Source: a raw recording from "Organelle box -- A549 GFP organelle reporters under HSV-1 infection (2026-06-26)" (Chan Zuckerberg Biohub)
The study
The archive films live A549 human lung adenocarcinoma cells, each well carrying one GFP-tagged organelle marker, uninfected or given mCherry-tagged herpes simplex virus 1 (HSV-1), on a spinning-disk confocal.

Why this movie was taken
It is one of 32 infected fields (wells B4 and C4, MOI 3) with this marker, alongside 9 uninfected fields (well A4); it was not chosen for what it shows. Top left: GFP-tagged ACTB, marking the actin cytoskeleton, as a maximum projection that may not span the cells' whole depth. Top right: label-free phase, reconstructed from brightfield, one plane. Bottom left: the virus's mCherry, which fills infected cells, one plane. Bottom right: Hoechst (DNA), one plane. Seven frames, at 0, 3, 6, 9, 12, 15 and 18 h after virus was added; 0.352 µm per pixel. Cells can move, divide or detach unseen between frames, and single planes miss what is out of focus. Fluorescence is shown with gamma 0.7 and fixed contrast; the brightest parts can saturate. Bleaching, drift and focus are not corrected. Fields of one well may overlap and are not independent replicates.

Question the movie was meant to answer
None is stated; it can be used to ask whether, when and in which cells the mCherry, GFP-ACTB, cell shape and DNA signals change after virus is added.

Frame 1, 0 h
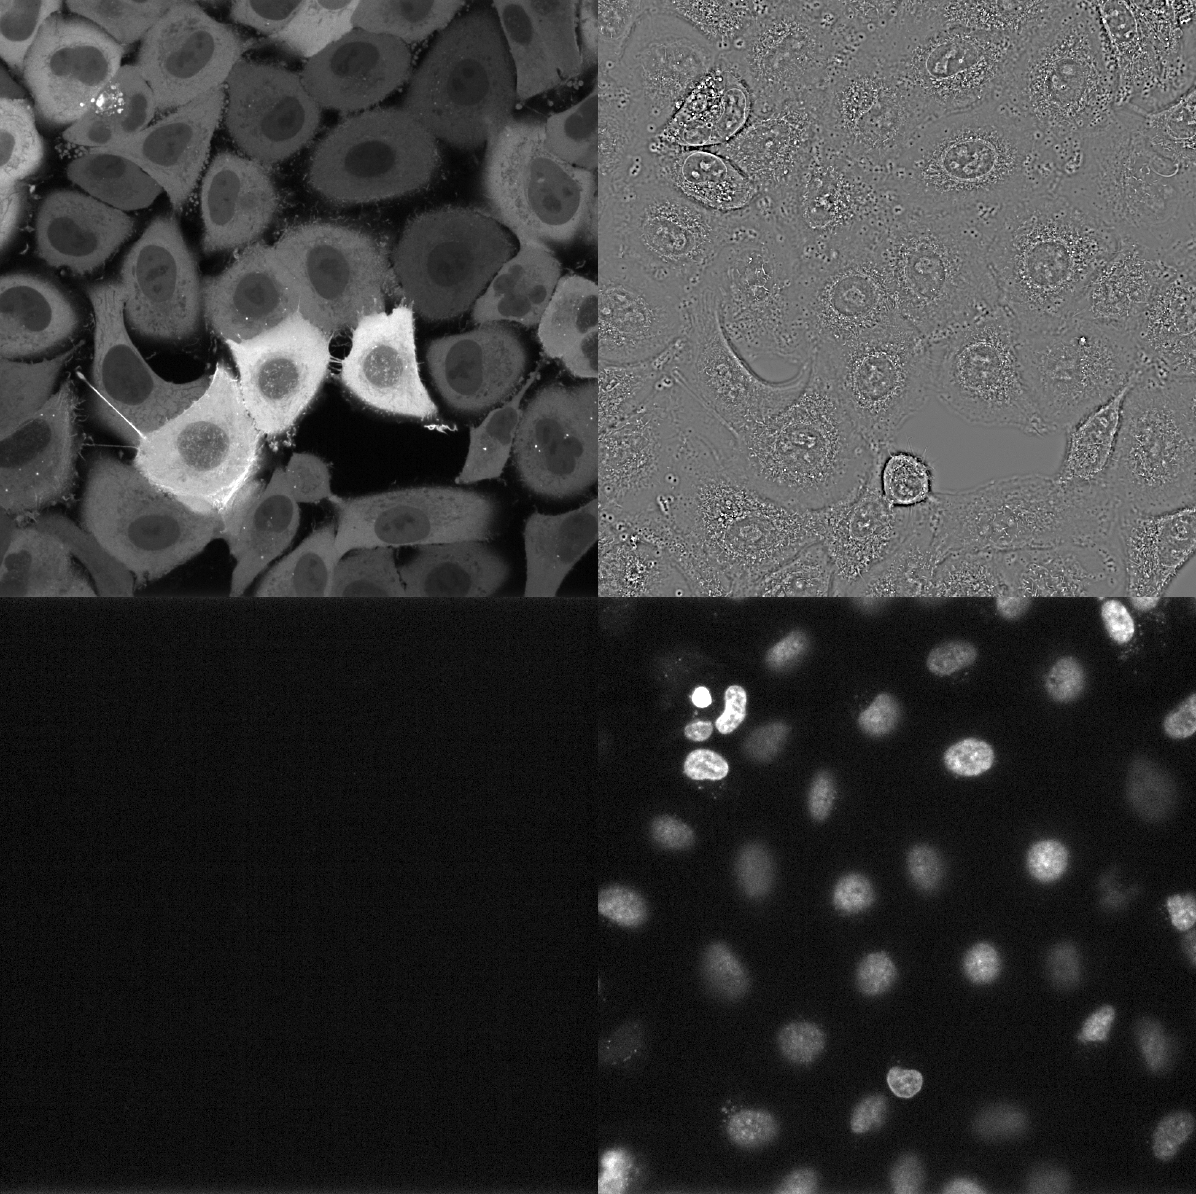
These A549 lung epithelial cells form a nearly closed, spread monolayer, and they have not yet made detectable viral product: the mCherry channel is empty, as expected at the moment of inoculation. Actin cycles between soluble monomer and filaments that build the cortex, protrusions and cell-cell contacts. Here GFP-ACTB is mostly diffuse in the cytoplasm and weaker in nuclei, suggesting a large unpolymerised pool, although thin filaments could be lost in the projection. Fine spikes fringe many cells. Three neighbours carry far more GFP-ACTB, probably from higher expression of the tag, with bright edges, a long straight process and thin strands bridging two of them beside a cell-free gap.

Most nuclei are oval with smooth, modest Hoechst signal and visible nucleoli in phase. A few cells already stand out. One small cell by the gap is rounded, and some nuclei are lobed. In a cluster near the upper left, one small, compact, very bright DNA body is probably a dying cell or its remnant; the brighter nuclei around it keep normal texture and nucleoli, so they need not be dying. These states predate any viral effect.

HSV-1 is known to deliver its genome to the nucleus, express genes in a cascade, build replication compartments that displace host chromatin, and round cells up. At MOI 3, most cells should receive virus, so the movie can test when mCherry appears relative to changes in actin, shape and DNA.

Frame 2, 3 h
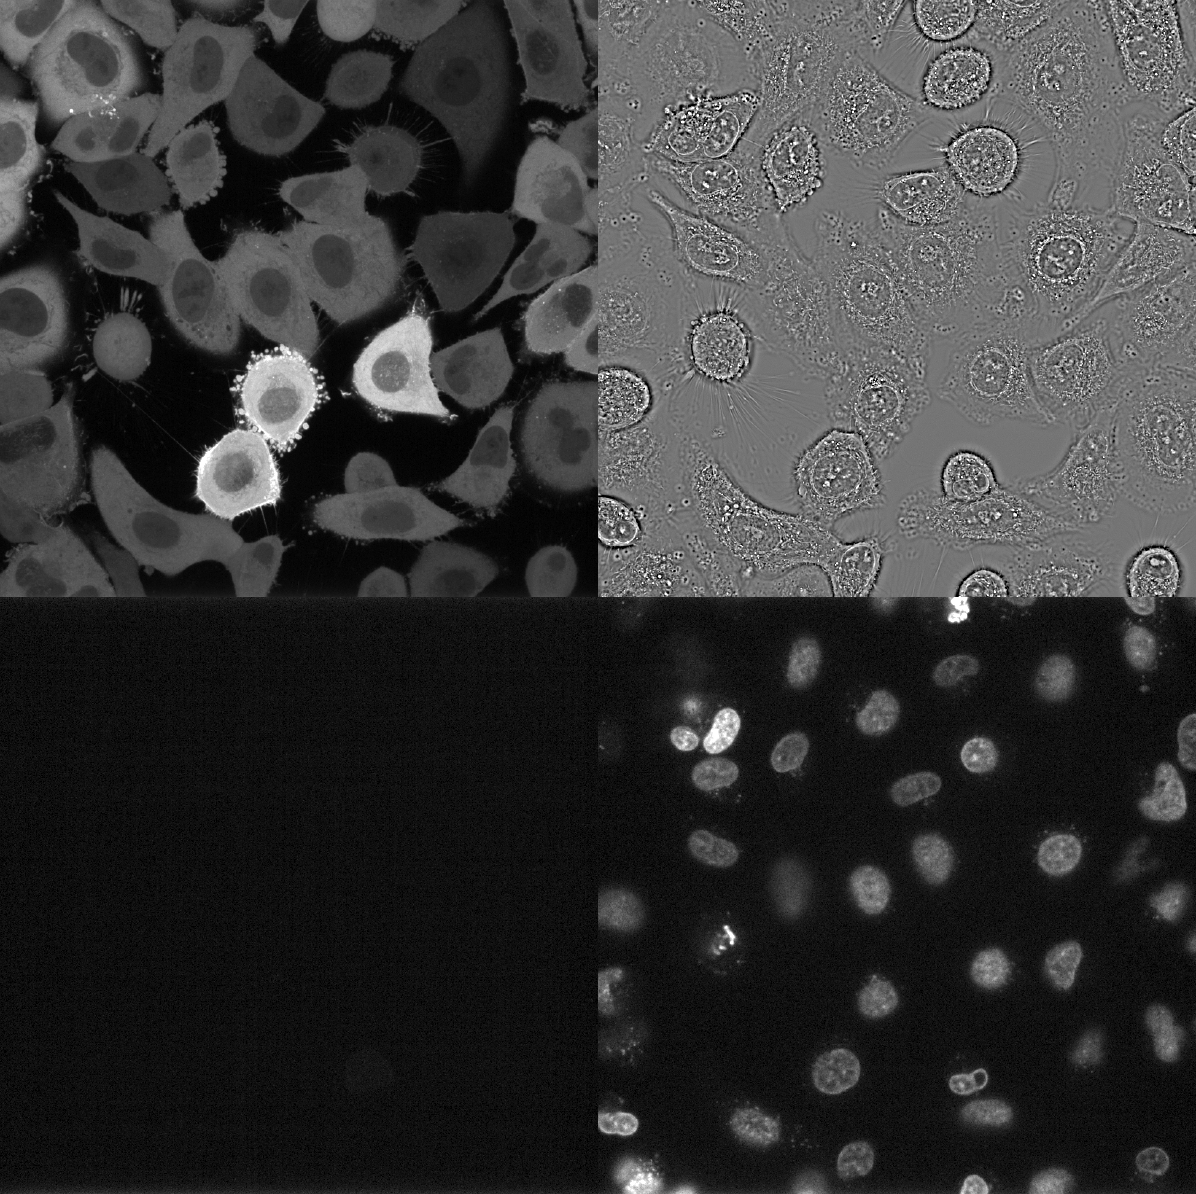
The monolayer is coming apart as many cells pull in their margins, opening wide gaps while their nuclei stay largely in place; the area covered by cells falls from about 88% to 71% of the field. One broad cell in the upper middle has become a ball ringed by radial actin-containing retraction fibres, left where adhesions outlast the shrinking edge. Its nucleus is whole but small and coarsely mottled, so the ball could be infected or just entering mitosis: rounding in other cells starts in early prophase, before the nuclear envelope breaks down (PMC3763371). Two of the three high GFP-ACTB cells also contract, and one is covered in blebs, suggesting cortical tension driving membrane off a weakened cortex. Other cells stay spread.

At least one round cell on the left is further on: its nuclear outline is gone and its DNA is condensed into bright bars, so it is probably in mitosis.

mCherry is barely but measurably above background in one small, rounded cell beside the gap, probably the one already rounded at 0 h. One lobe of its nucleus is already a chromatin rim around a dark centre, which favours early viral expression over autofluorescence. Retraction thus precedes clear reporter in most cells. Three uninfected fields gained covered area over these same hours, so retraction is not the layer's ordinary behaviour here. An early viral effect is the likelier cause, but those fields began sparser and their handling is not recorded, so an effect of the inoculum is not excluded.

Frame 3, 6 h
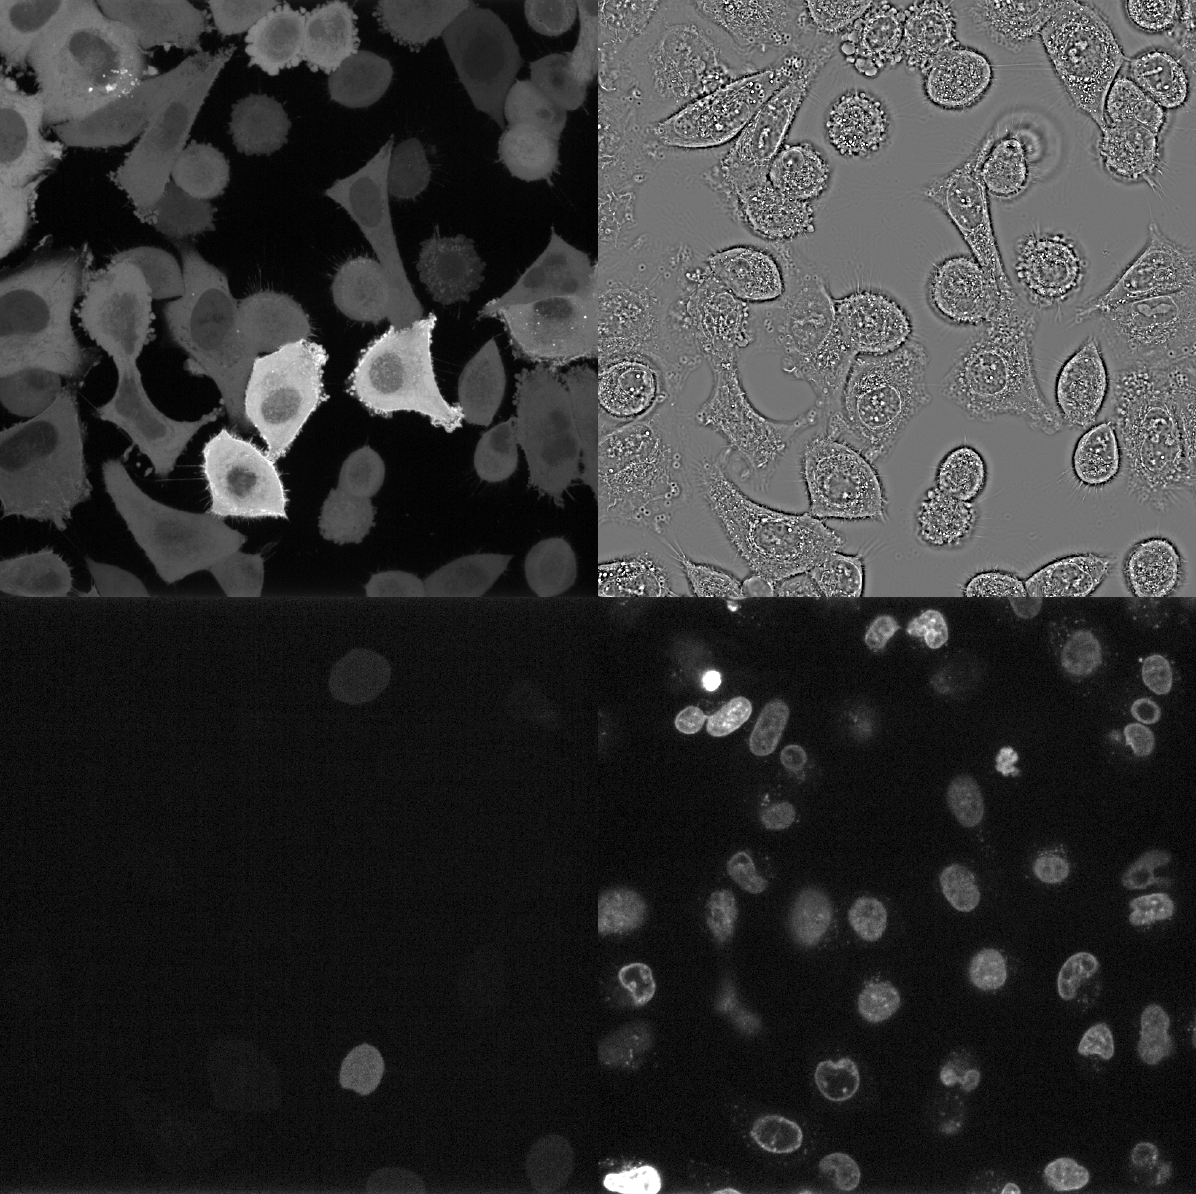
Viral gene expression is now clear in individual cells. The small round cell beside the gap, barely above background at 3 h, has filled with mCherry, so that earlier signal was probably early expression rather than autofluorescence. A compact cell near the top is also positive, and a few others are faint, including the lowest high GFP-ACTB cell. This spread probably reflects differences in genome delivery and early transcription; with a common HSV-1 protocol, onset in different cells can vary by more than 3 h (PMC5671993).

In that faint cell and its elongated neighbour, chromatin now lines the nuclear rim around a dim interior, consistent with growing viral replication compartments. A round cell at the left edge has the same rim with mCherry at background, so nuclear remodelling can accompany very weak reporter or come before it is detectable.

Retraction continues, but reporter does not predict it: the spindle cell touching the brightest mCherry cell has collapsed into a blebbed ball without detectable mCherry. Contractility is also reversible, as the blebbed high GFP-ACTB cell has respread, confining blebs to one corner, while the third has gained them along its edges.

Some cells are still cycling. The mitotic cell on the left is gone; two cells joined by a narrow waist there, the upper one blebbed, are probably its daughters. The upper-middle ball that had retraction fibres now probably holds its DNA as one bright, lumpy clump with no nuclear outline, consistent with mitosis, although fragmentation of a dying nucleus can look similar.

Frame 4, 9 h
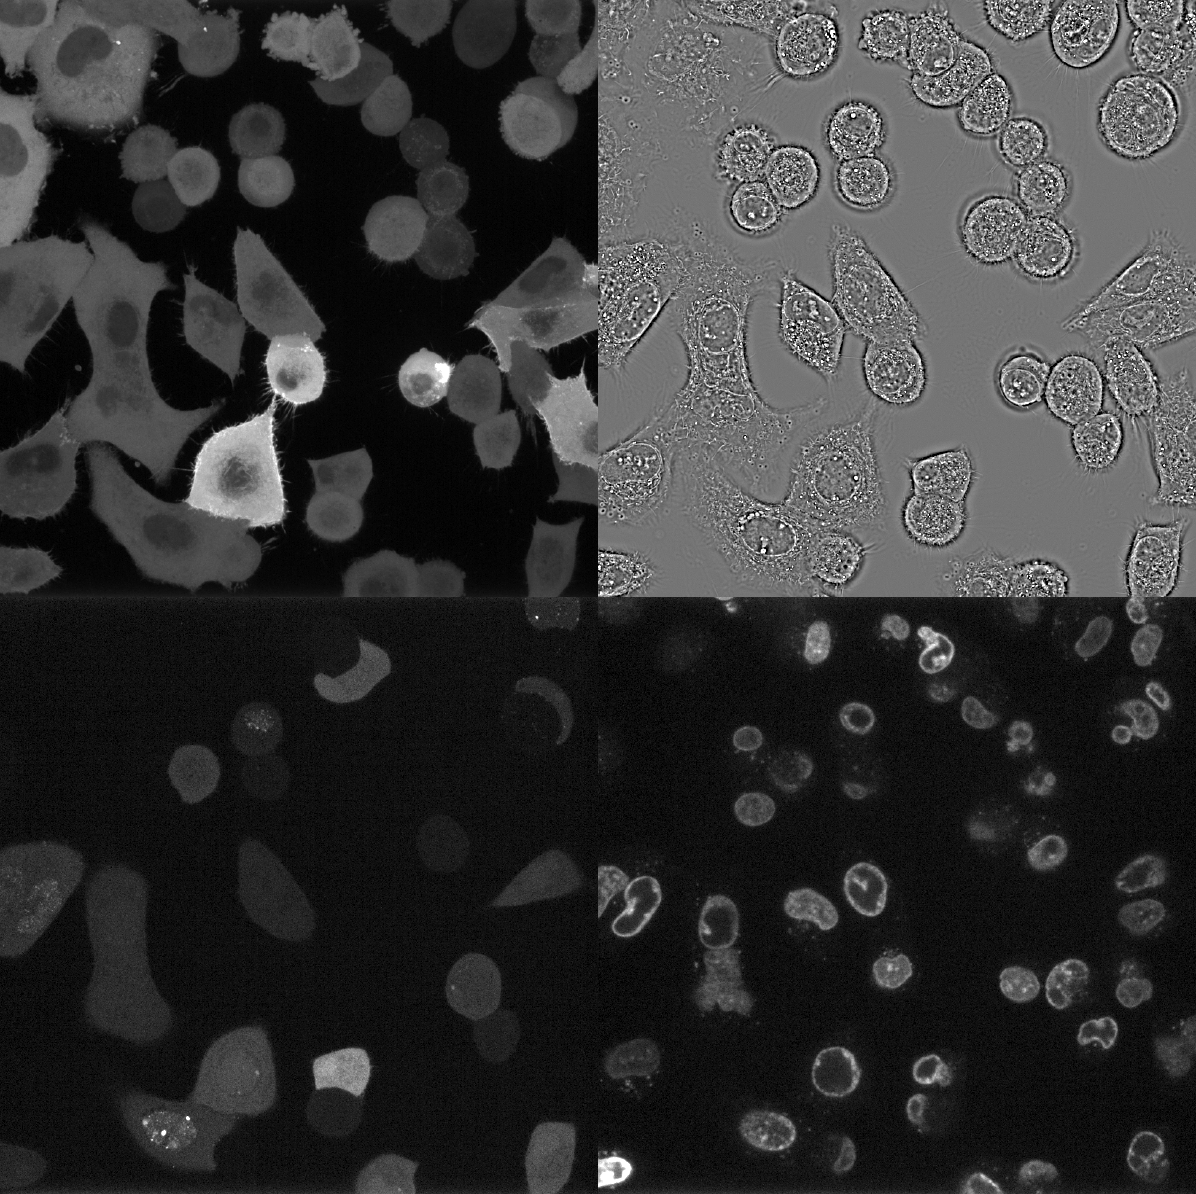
Infection has now become widespread: more than a dozen cells carry mCherry, at very different levels, as expected if viral expression takes off asynchronously. Many nuclei now have Hoechst signal pushed into a rim around a dim centre, consistent with expanding replication compartments, which are known to displace host chromatin outward as they grow (PMC6832731); no nucleus scored in three uninfected fields does this. In an elongated cell and a left-hand cell, mCherry also forms spots over the nucleus, perhaps viral protein gathering at replication or assembly sites if the mCherry is fused to one.

Rounding is extensive but still poorly matched to reporter. Two high GFP-ACTB cells become balls without clear mCherry, one with a dense actin mass at one side, whereas the third expresses mCherry and stays broadly spread. Blebbing has subsided in many cells: the ball beside the brightest mCherry cell is now smooth and faintly positive, so cortical attachment has probably recovered.

The upper-middle cell with clumped DNA has probably divided: two small balls with the same low GFP-ACTB now sit there, each with a re-forming nucleus and loose DNA fragments, which suggests faulty chromosome segregation. Both lack clear mCherry.

The two waisted cells on the left now look like one broad, evenly mCherry-filled body with more than one nucleus, one of them multilobed. Failed cytokinesis or viral fusion could explain this, so completed division there is less certain.

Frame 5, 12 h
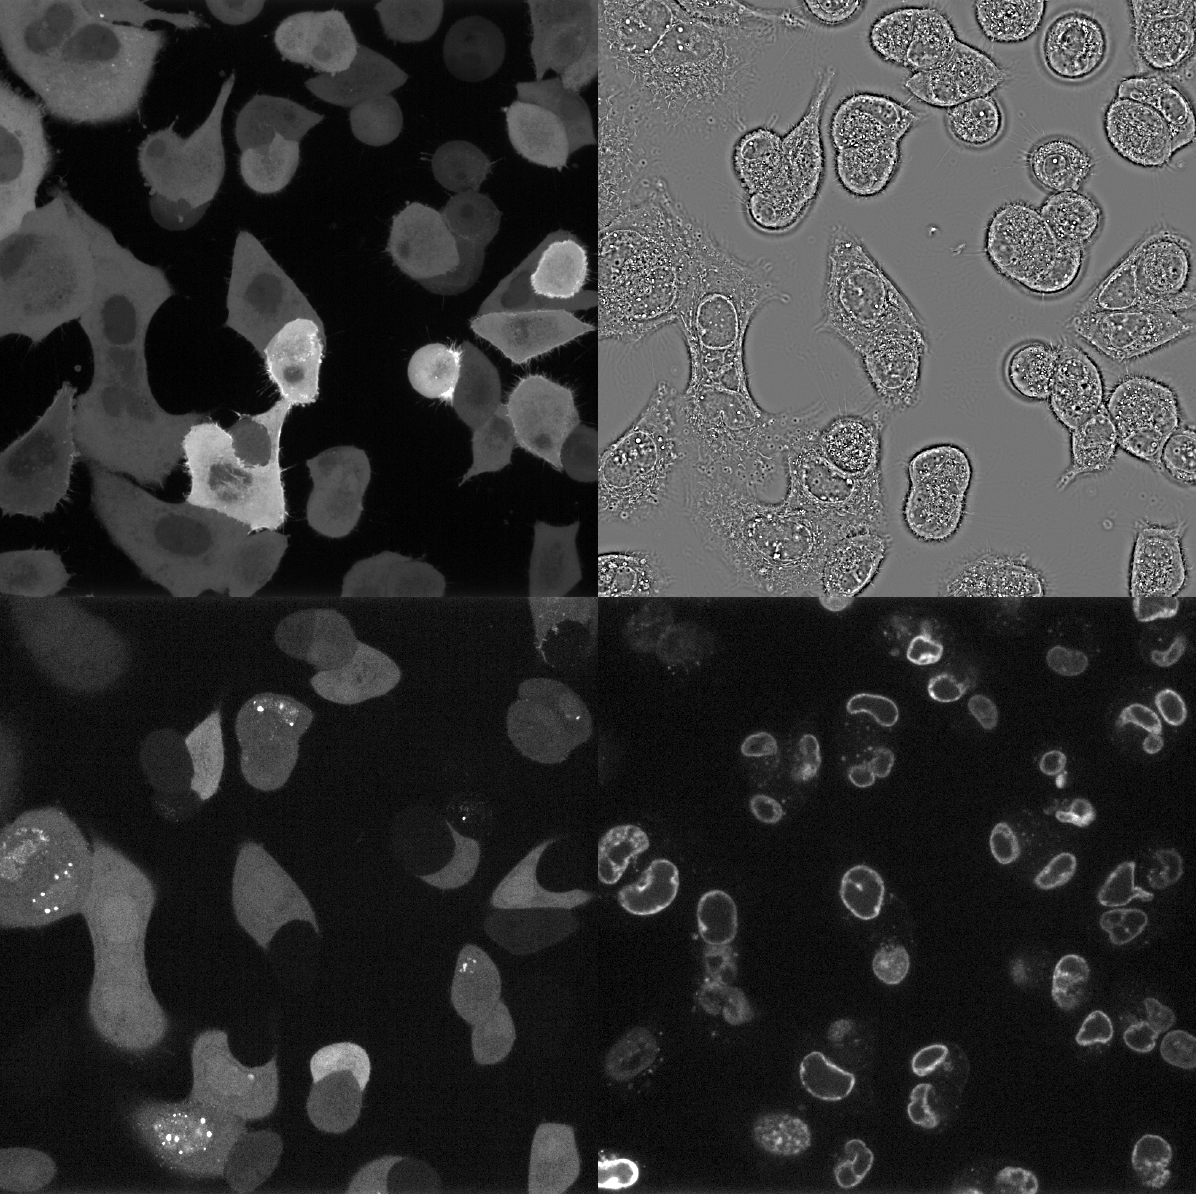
Viral expression keeps rising and spreading: previously dim cells now carry clear mCherry, the large upper-left cell has newly turned positive, and chromatin rims are sharper and found in about half of the nuclei scored, consistent with replication compartments still enlarging. In several cells mCherry also gathers into larger, brighter puncta, mostly over nuclei. They may be concentrated viral protein or reporter aggregates, and one plane cannot place them inside.

Two high GFP-ACTB cells still lack clear mCherry. One regains an elongated, spiky shape, and its Hoechst remains mottled rather than rimmed, so infection there may be absent or delayed. The other's dense actin mass now resolves into a spiked edge against its neighbour, suggesting a contact or adhesion site.

Rounding is partly reversible, as isolated balls pack into lobed groups and some extend processes. Abutting cells keep different GFP or mCherry levels, arguing against complete fusion there. The dim spindle cell by the gap has left its place; it is probably the mCherry-negative ball now indenting the infected high GFP-ACTB cell, whose nucleus has become kidney-shaped. Elsewhere too, mCherry-poor balls press notches into mCherry-positive neighbours, so such cell-on-cell packing is not unique to this pair.

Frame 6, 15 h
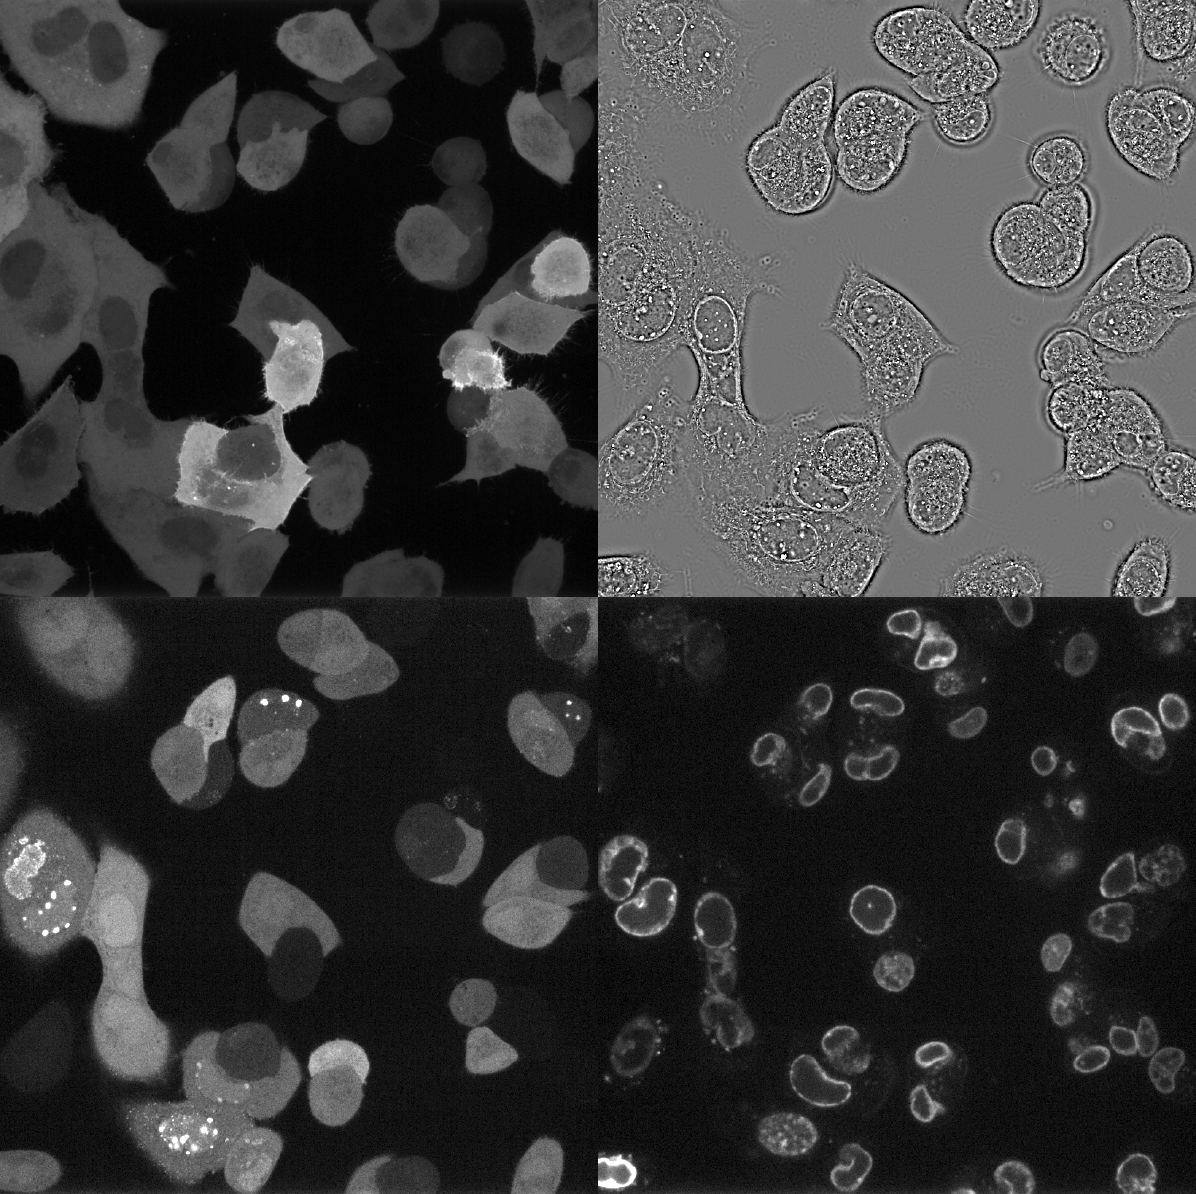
Viral product is still accumulating and concentrating at particular sites, and the cells, now in islands, mostly stay intact. mCherry strengthens in many cells, including the large upper-left one, and becomes faint but detectable in a spread cell at the lower left. In some cells small irregular spots have become fewer, rounder and brighter, perhaps by growth or merging of viral assemblies. In one left-hand cell, one dim-centred nucleus underlies a reticulated patch and its neighbour underlies discrete spots, suggesting different stages or organisation even within one cell.

Actin stays dynamic. The ball with the spiked edge has moved against its neighbours and spread that side into a ruffled, actin-rich patch, still without detectable mCherry. The spiky cell with the mottled nucleus is now weakly positive throughout its outline, so infection there was delayed rather than absent. The infected high GFP-ACTB cell nearly encircles the ball, which now has about a third of its mCherry, and its nucleus is a crescent, so the ball is either being enclosed or pressing from above. A crescent outer nucleus is typical of entosis (PMC10907354) but does not prove enclosure.

Thin GFP-ACTB lines cross the waisted body between nuclei. They could mark a cell boundary, but cytoplasm squeezed between GFP-poor nuclear lobes would look the same, so fusion or failed division remains possible.

